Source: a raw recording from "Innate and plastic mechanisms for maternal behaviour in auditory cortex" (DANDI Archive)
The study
Isolated mouse pups emit ultrasonic distress calls, and virgin females can learn to retrieve them while co-housed with a mother and litter. The authors imaged calcium in excitatory or inhibitory neurons of the auditory cortex of female mice during pure tones, recorded pup calls, and calls morphed to be faster or slower. The collection was made to ask how much of the cortex's sensitivity to pup calls is innate, and how experience with pups and oxytocin shape it.

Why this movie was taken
It is one recording of many, not chosen for what it shows. It films excitatory neurons in the left auditory cortex, in vivo, of a pup-experienced (co-housed) virgin female C57BL/6 mouse. Pup calls with changed intervals between syllables were played; sound times are not stored. One grey panel shows a calcium indicator (type not recorded); a cell brightens as calcium rises with firing. The clip runs 0 to 59.14 s (232 frames, about 0.256 s apart), cut from raw frames 1210-1443 of 2020. It is a centred 3-frame running mean (0.8 s), lightly smoothed, with fixed contrast and no motion or bleaching correction, so brief events are blurred and movement of the image is possible. Scale unknown; the picture may be rotated or mirrored.

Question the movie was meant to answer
Which cells, if any, change in brightness while morphed pup calls are played, when, and for how long?

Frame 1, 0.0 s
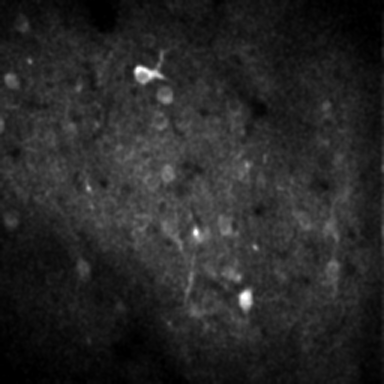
The excitatory neurons of auditory cortex, most of them pyramidal cells, receive sound-driven input from the thalamus and from each other. When one fires, calcium enters through voltage-gated channels and binds the indicator, which brightens within a fraction of a second and fades over roughly a second or more as calcium is pumped out. Excitatory cells here often answer sound sparsely, with inhibitory neighbours limiting their firing. In this co-housed female, the experiment asks which cells still respond when the intervals between pup-call syllables are altered, testing how experience shapes their tuning to call rhythm.

At this moment most of the population looks quiet: many somata barely stand out from the diffuse glow of neuropil, the mesh of fine dendrites and axons. Several form rings, as expected when the indicator fills cytoplasm but is excluded from the nucleus. One very bright neuron keeps such a dark nucleus and extends branching processes, probably dendrites. Another, in the close-up, glows throughout its soma, which may mean strong calcium, indicator in the nucleus, or an overfilled, unhealthy cell. One frame cannot separate firing from high expression; only later rises and falls can. Dark gaps are probably vessels or unlabelled cells.

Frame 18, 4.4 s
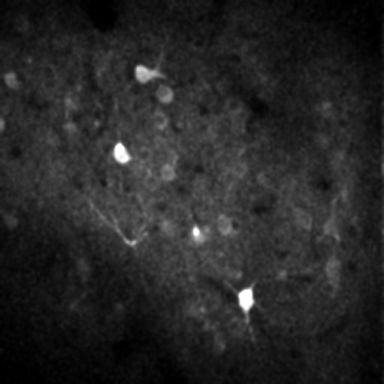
A few excitatory neurons fire strongly while most of their neighbours stay quiet, the sparse activity expected here. One neuron, indistinguishable from neuropil until 2.8 s, appears as a ring by 3.6 s and is intensely bright at 4.1–4.4 s. This growing calcium load suggests a burst or repeated spikes rather than a single spike. Its dark nucleus is lost by then, probably to display saturation and out-of-focus glow. The filled neuron beside the dark vessel-like gap dims clearly until 3.3 s, then flares between 3.6 and 4.4 s, revealing several dendrites. That makes an unhealthy, permanently overfilled cell less likely. Nearby somata stay in place and barely change, arguing against a focus shift.

A compact body with a halo, between that neuron and the tissue centre, is brightest from about 1 to 3.3 s and then begins to fade; it is probably a thick dendrite or the cap of a soma just out of plane. Thin processes light up separately: some around 1.5–2 s fade within a second or two, though the tissue moves slightly then, and a V-shaped one appears at 4.4 s. They are probably dendrites carrying back-propagating spikes or local calcium events, their parent somata perhaps out of plane. The bright branching neuron brightens again to 1.8 s, then dims. Without sound times, shared call drive and spontaneous firing cannot be separated.

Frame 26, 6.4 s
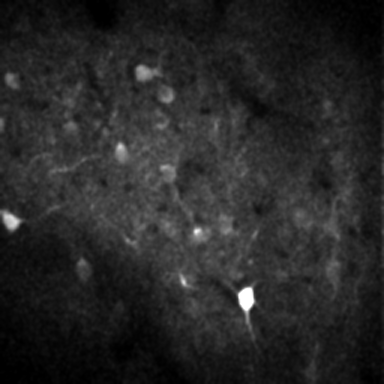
Activity passes from one excitatory neuron to another rather than spreading across the population. The neuron that flared by 4.4 s fades steadily from about 4.6 s, losing half its signal in about 2 s, consistent with a burst ending and calcium being pumped out. The V-shaped dendrite fades over the same period. As they decline, a dim soma where the bright neuropil ends, here called the margin neuron, begins to brighten around 5.1–5.4 s and is strongly bright by 6.1 s, with a thin process, probably a dendrite, leading from it. This probably reflects repeated spiking. The filled neuron beside the vessel stays saturated, so continued firing and slow decay cannot be told apart.

A winding process between the margin neuron and the fading one also lights up by 5.6–5.9 s, and a bright spot with a short fibre appears nearer the filled neuron at about 6 s. Nearby somata keep their place and brightness, so these are probably calcium events in dendrites or axons rather than structures moved into the plane. The winding process rises with the margin neuron and may belong to it, though no direct connection is visible. A faint soma in the darker region beyond the neuropil edge is only starting to brighten.

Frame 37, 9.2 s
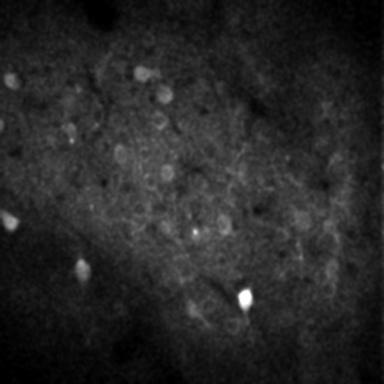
Two more excitatory neurons fire as the earlier responders recover, so activity still moves between single cells. The faint soma in the dark region below the tissue edge climbs from 6.4 s to a peak near 7.7 s, then dims but stays above its starting level at 9.2 s. This is probably a short burst followed by calcium clearance; nearby somata hold their brightness or fade, so a focus change is unlikely.

From about 7.4 s a soma with a tapering process, lying at the tissue edge close to the vessel-like gap, emerges too and peaks near 8.2 s. Soma and process rise together while other somata stay steady, so this is probably a weak burst whose calcium signal extends into a dendrite.

The margin neuron dims modestly. A central neuron, the one that flared by 4.4 s, fades until its dark nucleus reappears, showing its earlier filled look came from calcium load. The filled neuron beside the vessel keeps a saturated core, but the saturated area shrinks and its dendrites fade, so calcium is falling there. The winding process vanishes by about 7.4 s, while the margin neuron is already declining.

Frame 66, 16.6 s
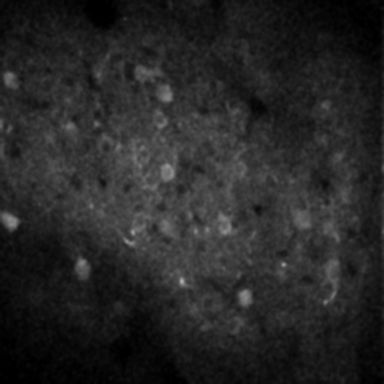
The population returns to sparse, weaker firing as the filled neuron beside the vessel finally recovers. Its core is still partly saturated at 10.5 s, then it dims steadily to a modest glow by 16.6 s. This decline, lasting several seconds, suggests a large calcium load being cleared, perhaps with firing that tapers off. Its soma stays filled even when dim, so saturation alone does not hide its nucleus; indicator may have entered it, or the plane may miss it.

A neuron with one thick process fires briefly, brightening in soma and process from 11.3 s, peaking at 12.0 s and fading within about 2 s. The neuron below the edge refires weakly near 15.9 s, and the margin neuron is rising again by 16.6 s, while other somata hold steady.

Fine processes also flash in turn. From about 9.5 s a straight central process, a compact spot and a bright spot with branching fibres along the tissue edge light up together, peaking at 10.2–10.8 s. Their shared time course suggests one neuron's arbor crossing the plane at several points, its soma not evident. A group of processes on the vessel-side flank follows at 12.8–13.3 s, and a curved segment at the edge at 15.4–16.6 s. These are probably dendritic or axonal calcium events.

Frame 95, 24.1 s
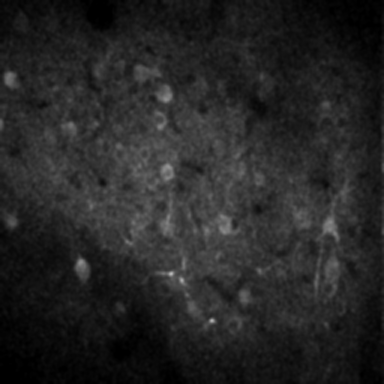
Several excitatory neurons become active within about 1.5 s, a change from the earlier cell-by-cell pattern. The margin neuron peaks first, at 17.2 s. By 17.7 s a neuron on the vessel-side flank, barely visible at 16.6 s, fires strongly enough to fill its soma, one thick upward process and shorter lower ones with calcium. This shape suggests a pyramidal cell, with spikes probably spreading back into its dendrites. It fades quickly at first, then slowly, staying above its starting level at 24.1 s. A weaker neuron far across the field peaks at 17.9 s. The tissue-edge neuron with the tapering process, faintly active near 8 s, rises last, peaks at 18.4 s and then fades. Most neighbours stay steady, so shared input is plausible, but coincidence or a call cannot be decided.

The arbor made of the edge spot, compact spot and straight central process flashes again at 17.2 s. The neuron below the edge dims by 21.5 s, then fires again by 22.8 s. A V-shaped process flashes then, and beaded edge processes light at 24.1 s. A straight process beside the flank neuron also appears without its soma rebrightening, so it probably belongs to another cell.

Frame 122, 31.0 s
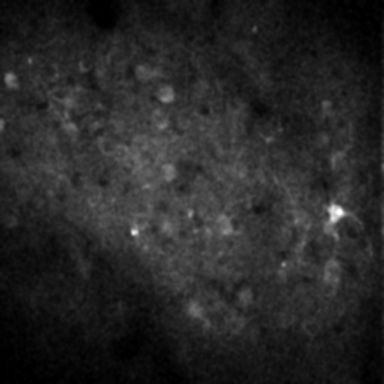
Firing again moves from one excitatory neuron to the next, and two of them repeat. The pyramidal-shaped neuron on the vessel-side flank fades until about 26 s, then refires and peaks at 27.1 s, calcium again filling its soma, upward process and lower ones; most of that is gone by 29.7 s. Its second burst comes 9.4 s after the first, so it could follow a repeated call, but spontaneous firing fits as well. The tissue-edge neuron and its tapering process start to rise near 28.2 s, peak at 28.7 s and fade; this start comes about 10 s after its last one, as that did after its faint event near 7.7 s. The neuron below the edge declines from 25.1 s almost into background.

By 31.0 s a much brighter soma with a curved process stands just above the pyramidal neuron, whose own soma remains visible and dim, so this is probably a separate neighbour bursting.

The straight central process, compact spot and edge spot flash together at about 25.6 and 27.6 s, again as parts of one arbor. Activity then flickers at a lower level, clearest at the edge spot, through 31.0 s, so this arbor probably carries repeated events.

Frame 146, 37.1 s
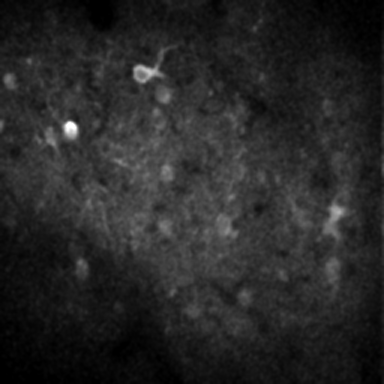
Excitatory neurons now fire in small, nearly simultaneous groups, separated by near quiet. The neuron just above the pyramidal cell stays bright through 32.0 s, then fades, with a small second rise near 35.3 s. A ring-shaped neuron near the vessel-like gap fires briefly, rising at 32.3 s, peaking at 32.8 s and half gone within about half a second, so it probably fired few spikes. By 33.8 s the upper neuron's curved process is gone while the pyramidal cell's upward and lower processes fill with calcium. That switch supports two overlapping cells. This third pyramidal burst comes about 6.7 s after the second, against 9.4 s before, so it follows no fixed rhythm. The neuron below the tissue edge also fires by 34.1 s, and both decline over the next 3 s.

Between 36.1 and 37.1 s another group switches on: a ring-shaped neuron with a branching dendrite, which is the one that was bright at the start, a soma filled to saturation, and weakly its neighbour. Other somata barely change, so a depth shift alone is unlikely. Shared input, perhaps a call, is plausible but unproven.

The arbor with the bright edge spot flashes once more at 33.0 s, its central process included, then fades: transient activity rather than a fixed deposit.

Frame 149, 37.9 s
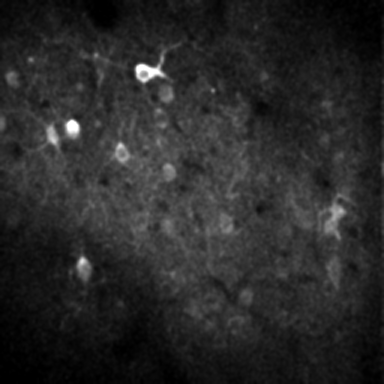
The coordinated activity that began around 36–37 s grows to include more cells. The ring-shaped neuron with the branching dendrite brightens until its cytoplasm is near saturation at 37.6 s, consistent with repeated spikes adding calcium faster than it is cleared. Its nucleus stays darker, so its ring shape reflects nuclear exclusion of the indicator rather than a small calcium rise. The elongated neighbour of the saturated soma brightens steadily and its dendrites become visible; the neuron below the tissue edge also brightens, mostly after 37.4 s.

The central neuron that flared at about 4 s returns as a bright ring by 37.6 s, doubling its brightness within about half a second. The tissue moves sideways at the same time, by roughly a tenth of a soma's width, and fine processes change around the pyramidal cell, so depth may have changed a little as well. Other ring-shaped somata keep their brightness through the movement, however, so the central neuron probably fires, more weakly than the first time. Five neurons rising within about a second makes shared input plausible, but a cause cannot be assigned from this one episode.

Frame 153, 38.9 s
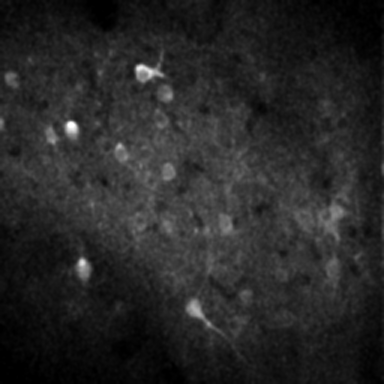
The group active since about 36–37 s is now recovering while another excitatory neuron starts to fire. The branching ring neuron dims and its distal dendrites fade before its soma, probably because thin processes hold little indicator and clear calcium quickly. The elongated neuron loses its visible dendrites, and the central ring neuron fades after about 38.1 s. Steady somata beside them make calcium clearance likely. The filled soma beside the elongated cell only begins to dim, and the neuron below the tissue edge stays bright, peaking at 38.7 s.

At the tissue edge, a soma and its long tapering process emerge from 38.4–38.7 s and brighten by 38.9 s, suggesting spikes whose calcium signal extends into a dendrite. This is the edge neuron seen near 8, 18 and 28 s. Its rises start at about 7.7, 17.9, 28.2 and 38.7 s, a spacing of just over 10 s that is hard to reach by chance. The flank pyramidal cell does not join strongly this time, so the timing belongs to this neuron rather than to a fixed group. Regularly repeated sound would explain it, though the sound times are missing.

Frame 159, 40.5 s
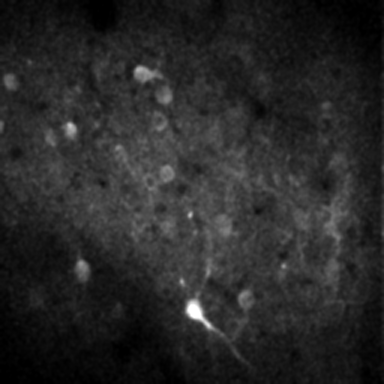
The tissue-edge neuron now dominates, firing while the earlier group clears its calcium. Its soma climbs steadily from 38.9 s to saturation by about 39.7–39.9 s and stays there, so it probably keeps spiking over a second or more. Its tapering process brightens too, and a thin process running from the opposite pole deeper into the tissue becomes clear by 40.2 s. This process was also faintly visible in the burst near 18 s, so it is probably the same cell's dendrite, as expected if spikes spread into dendrites on both sides of the soma.

Two compact spots switch on beside it, one near the edge at 39.4 s and one deeper in the tissue at 39.7 s; the deeper one peaks by 40.2 s, then dims. They are probably dendrites or axons crossing the plane, perhaps of other cells.

The branching ring neuron, the filled soma and the neuron below the edge all dim, without refiring. From 40.2 s the filled neuron beside the vessel brightens by roughly half, with its nucleus dark and a process below it. The tissue texture is otherwise steady and other somata keep their brightness, so this is probably a small calcium event in a cell that has been quiet since about 16 s.

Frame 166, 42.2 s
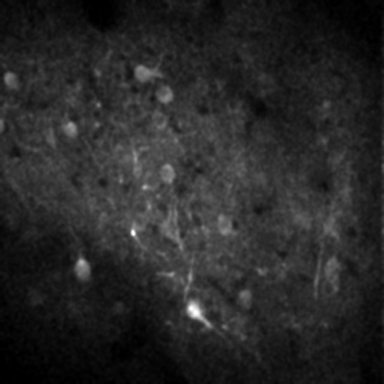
The tissue-edge neuron is probably ending its burst and starting to clear calcium. Its soma stays saturated until about 41.5 s, then its margins dim while the core remains bright. Its tapering dendrite loses its far end first, as expected if thin processes clear calcium faster, although tilting out of the plane would look similar. The branching ring neuron and the filled soma keep dimming, and no new soma fires strongly.

Meanwhile the arbor at the tissue edge fires: from 41.5 s its bright spot and branching fibres, a compact spot and a straight central process all light together, the combination that flashed near 10.5, 17, 27.6 and 33 s. Such repetition points to calcium in one neuron's processes, probably dendrites, its soma not evident. Paired strands deeper in the tissue and a straight process on the vessel-side flank appear as well. The tissue texture changes a little at this moment, so for these a small depth shift could contribute.

The process from the edge neuron's opposite pole fades after about 41.2 s, and by 42.2 s a different one appears near the soma, linked with the paired strands. It probably belongs to another cell, so the fading of the first process fits calcium clearance after the burst.

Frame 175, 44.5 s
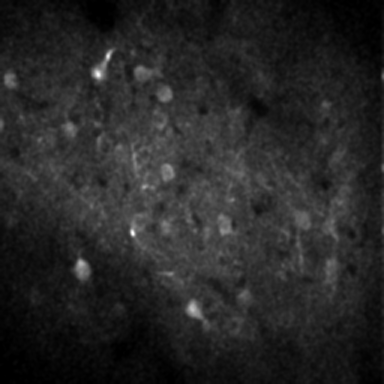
A strong burst begins in the excitatory neuron with one thick process, which has been quiet since its brief event near 12 s, while the tissue-edge neuron keeps clearing calcium. Soma and process are only faint at 44.0 s, yet by 44.5 s both are near saturation. Adjacent somata barely change, so a focus shift alone is unlikely. Such a fast, large rise suggests several closely spaced spikes, probably spreading back into a main dendrite. Whether a call drove it is unknown.

The neuron below the edge also refires: it brightens by about half from 42.2 s to a peak at 43.0 s, then declines. The two bursts are more than a second apart, so firing is again sparse and sequential.

The tissue-edge neuron dims throughout and its tapering dendrite shortens, confirming that its burst has ended. The edge spot and the straight central process both fade at 43.0 s and return by 43.5–44.0 s, with the compact spot between them, while the tissue texture stays stable. This joint change is best read as two calcium events about 2 s apart in one arbor. The paired strands disappear independently.

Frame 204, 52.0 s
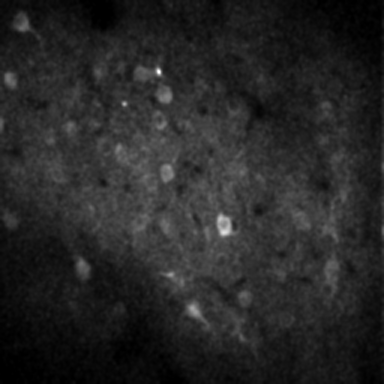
Single excitatory neurons keep firing in turn, and one repeats at a regular interval. The neuron with the thick process peaks at 45.1 s and is almost lost by 50.7 s, so its burst was brief. The central neuron that fired near 4 and 38 s becomes a bright ring by 45.8 s and saturates by 46.3 s, its dark nucleus hidden, then declines to near baseline by 52.0 s, as expected for calcium clearance after repeated spikes. The neuron below the edge rises again to a peak at 46.6 s, then fades slowly.

The tissue-edge neuron makes a small extra rise near 45.5 s, dims until 48.1 s, then refires by 48.6–49.7 s with its tapering dendrite visible again. Its main rises start at 7.7, 17.9, 28.2, 38.7 and 48.4 s. Spacing this even is very unlikely by chance; regularly repeated sound would explain it, and an internal rhythm cannot be excluded from these frames alone.

The ring-shaped neuron near the vessel-like gap, which fired at 32.8 s, rises again and peaks at 51.5 s while its neighbours stay steady. The distant neuron with a process seen near 18 s fires at almost the same time, and the margin neuron weakly. The edge arbor falls silent after about 48 s; compact spots flash elsewhere by 51.5 s, probably in dendrites or axons.

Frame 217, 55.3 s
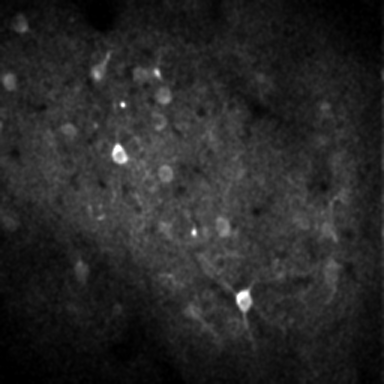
Excitatory firing moves from single cells to a nearly simultaneous pair. The ring-shaped neuron near the vessel-like gap dims steadily over about 3 s while nearby somata hold their brightness, supporting a brief burst followed by calcium clearance. The neuron with one thick process, active near 12 and 45 s, flares again by 53.0 s, peaks at 53.5 s, then fades; calcium filling both compartments suggests spikes spreading into a main dendrite. The tissue-edge neuron keeps recovering without refiring.

By 54.8 s two well-separated neurons begin to rise, and both approach saturation by 55.3 s. One is the central neuron, firing for the fourth time, its nucleus still darker; the other is the filled neuron beside the vessel, dim since about 16 s apart from a small event at 40.7 s, which again reveals several dendrites leaving in different directions. The tissue moves by roughly a tenth of a soma's width from 54.3 s, but somata between them stay steady, so both probably fire repeatedly. Shared input, perhaps a call, is plausible, but one coincidence cannot show it.

Compact spots brighten with them, probably dendrites or axons crossing the plane. Two were already bright at 52.0 s and had faded before the movement began, so repeated activity is the likelier reading. A third lies where the haloed body faded after the start.

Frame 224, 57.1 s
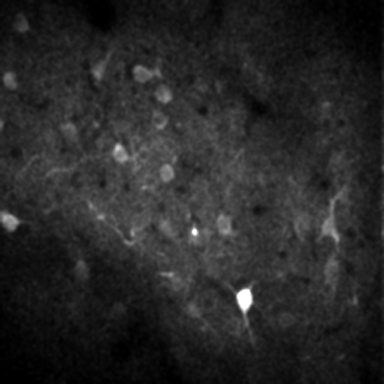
The pair of neurons that rose together now diverges, while others join. The filled neuron beside the vessel, with its several dendrites, climbs to full saturation by 55.8 s and stays there, its nucleus hidden, probably because it keeps spiking. Its partner, the central neuron, peaks at 55.6 s, then loses half its signal in about 1.5 s, much as after its earlier bursts, as expected after a shorter train of spikes. The shared onset therefore did not lead to matched responses. Two compact spots nearly vanish by 56.3 s; the tissue is still settling from its movement, so depth may contribute there.

The flank pyramidal neuron brightens in soma and upward dendrite from 55.6 s, peaks near 56.3 s and fades slightly. Its rise is weaker than its earlier bursts but involves the same processes, which favours firing.

The margin neuron, last strongly active near 17 s, fires from 56.3 s and peaks at 57.1 s, its brightness roughly tripling. A winding process between it and the central neuron lights from 56.6 s, as it did during the margin neuron's burst near 6 s. Its brightening with the margin cell while the central neuron fades makes it more likely a dendrite or axon active with that cell than a structure merely entering the plane.

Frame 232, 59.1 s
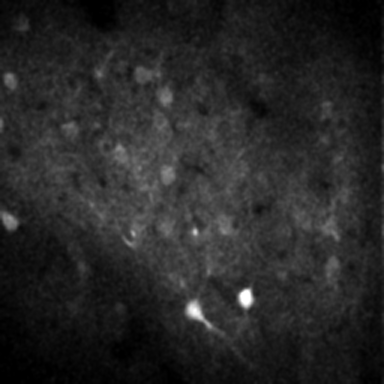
The tissue-edge neuron, recognisable by its tapering dendrite, fires again as the earlier group clears its calcium. Its soma is only a faint patch until 58.4 s, but soma and dendrite are bright by 58.9 s and brighter still at 59.1 s; the thin process at its opposite pole reappears too. No other soma brightens comparably, which favours a real burst. The clip stops during the rise, leaving its peak unseen. This is the sixth rise, starting at 58.6 s after 7.7, 17.9, 28.2, 38.7 and 48.4 s. A mean spacing of 10.2 s, varying by only about 0.3 s, makes a regular drive very likely; repeated calls are the obvious candidate, but these frames do not show the sound.

The filled neuron beside the vessel stays saturated at its core, but its dendrites fade and its bright outline shrinks, suggesting its burst is ending. Its former partner and the flank pyramidal neuron dim too. The margin neuron falls from its peak but remains well above its starting level.

The straight central process, compact spot and bright edge spot flash together once more, peaking at 57.6–57.9 s, with a curved fibre at the edge. They are the same arbor that fired near 10.5, 17, 27.6, 33, 42 and 44 s, so calcium in one neuron's processes is a better reading than drift.

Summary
Excitatory neurons of auditory cortex combine thalamic and local input, and each burst of spikes loads the cell with calcium that takes seconds to clear. Here firing was sparse: usually one or a few somata flared while neighbours stayed near baseline, as known from awake rat auditory cortex, where sounds strongly drive under 5% of neurons at any instant (PMC2214813). Most active neurons repeated. The central neuron peaked near 4, 38, 46 and 55.6 s; the neuron with one thick process near 12, 45 and 53.5 s; the ring neuron near the gap at 32.8 and 51.5 s; the margin neuron near 6.7, 17.2 and 57 s, weakly at 51 s; the flank pyramidal cell near 17.7, 27.1, 33.8 and 56.3 s; the neuron below the edge near 7.7, 15.9, 22.8, 34.3, 38.7, 43.0 and 46.6 s. The branching neuron fired at the start and near 37.6 s. The filled neuron beside the vessel was saturated from about 4.4 to 10.5 s and again from 55.8 s. The edge neuron with the tapering dendrite started rising at 7.7 (weakly), 17.9, 28.2, 38.7, 48.4 and 58.6 s.

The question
The movie answers which cells brighten, when, and roughly for how long, but sound times are missing. Most somatic signals lost half their height within about 1–2.6 s of their peak; the filled neuron beside the vessel needed nearly 8 s. These are calcium durations, lengthened by the indicator and averaging, not firing durations, and saturation hides some peaks. Only the edge neuron kept a regular time. Counted from the start of the recording, its rises fall at the same point of a 10.24 s cycle. It keeps the same cycle and point in another recording of this mouse with tempo-altered calls, and two neurons of a second mouse do so too. That points to a drive timed by the experiment, most simply the repeated sound, rather than an internal rhythm. The other neurons' onsets scatter through the cycle, so they could be spontaneous, or could respond only to certain tempos. Sideways movement was small, up to about a tenth of a soma's width, mainly near 1.3, 37–40 and 54–56 s; steady somata show that it does not explain the main events.

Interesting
1. The edge neuron fired in every 10.24 s cycle of this clip, but its strength varied: weak near 8 s, strongest near 40 s. If each cycle carries one call, the variation may reflect call tempo or adaptation. Confidence is high for the locking, moderate that sound is the cause, low for tempo. Aligning all 2020 frames to the stimulus order, and recording in silence, would test it.

2. Neurons that began together did not stay together: the pair at 55 s diverged, and the flank cell fired near the edge neuron at 18 and 28 s but not strongly at 39 s. Groups near 18, 37 and 55 s look coordinated, yet near-simultaneous onsets over the whole clip were not clearly more frequent than chance. Confidence in shared input is low; trial-by-trial correlations over the full recording would test it.

3. A bright spot with fibres at the tissue edge, a compact spot and a straight central process flashed together near 10.5, 17, 27.6, 33, 42, 44 and 58 s, and vary together in another recording of this field. They are probably parts of one neuron's dendritic arbor, its soma not identified. Confidence is moderate; volumetric imaging with a calcium-independent second label would settle it.

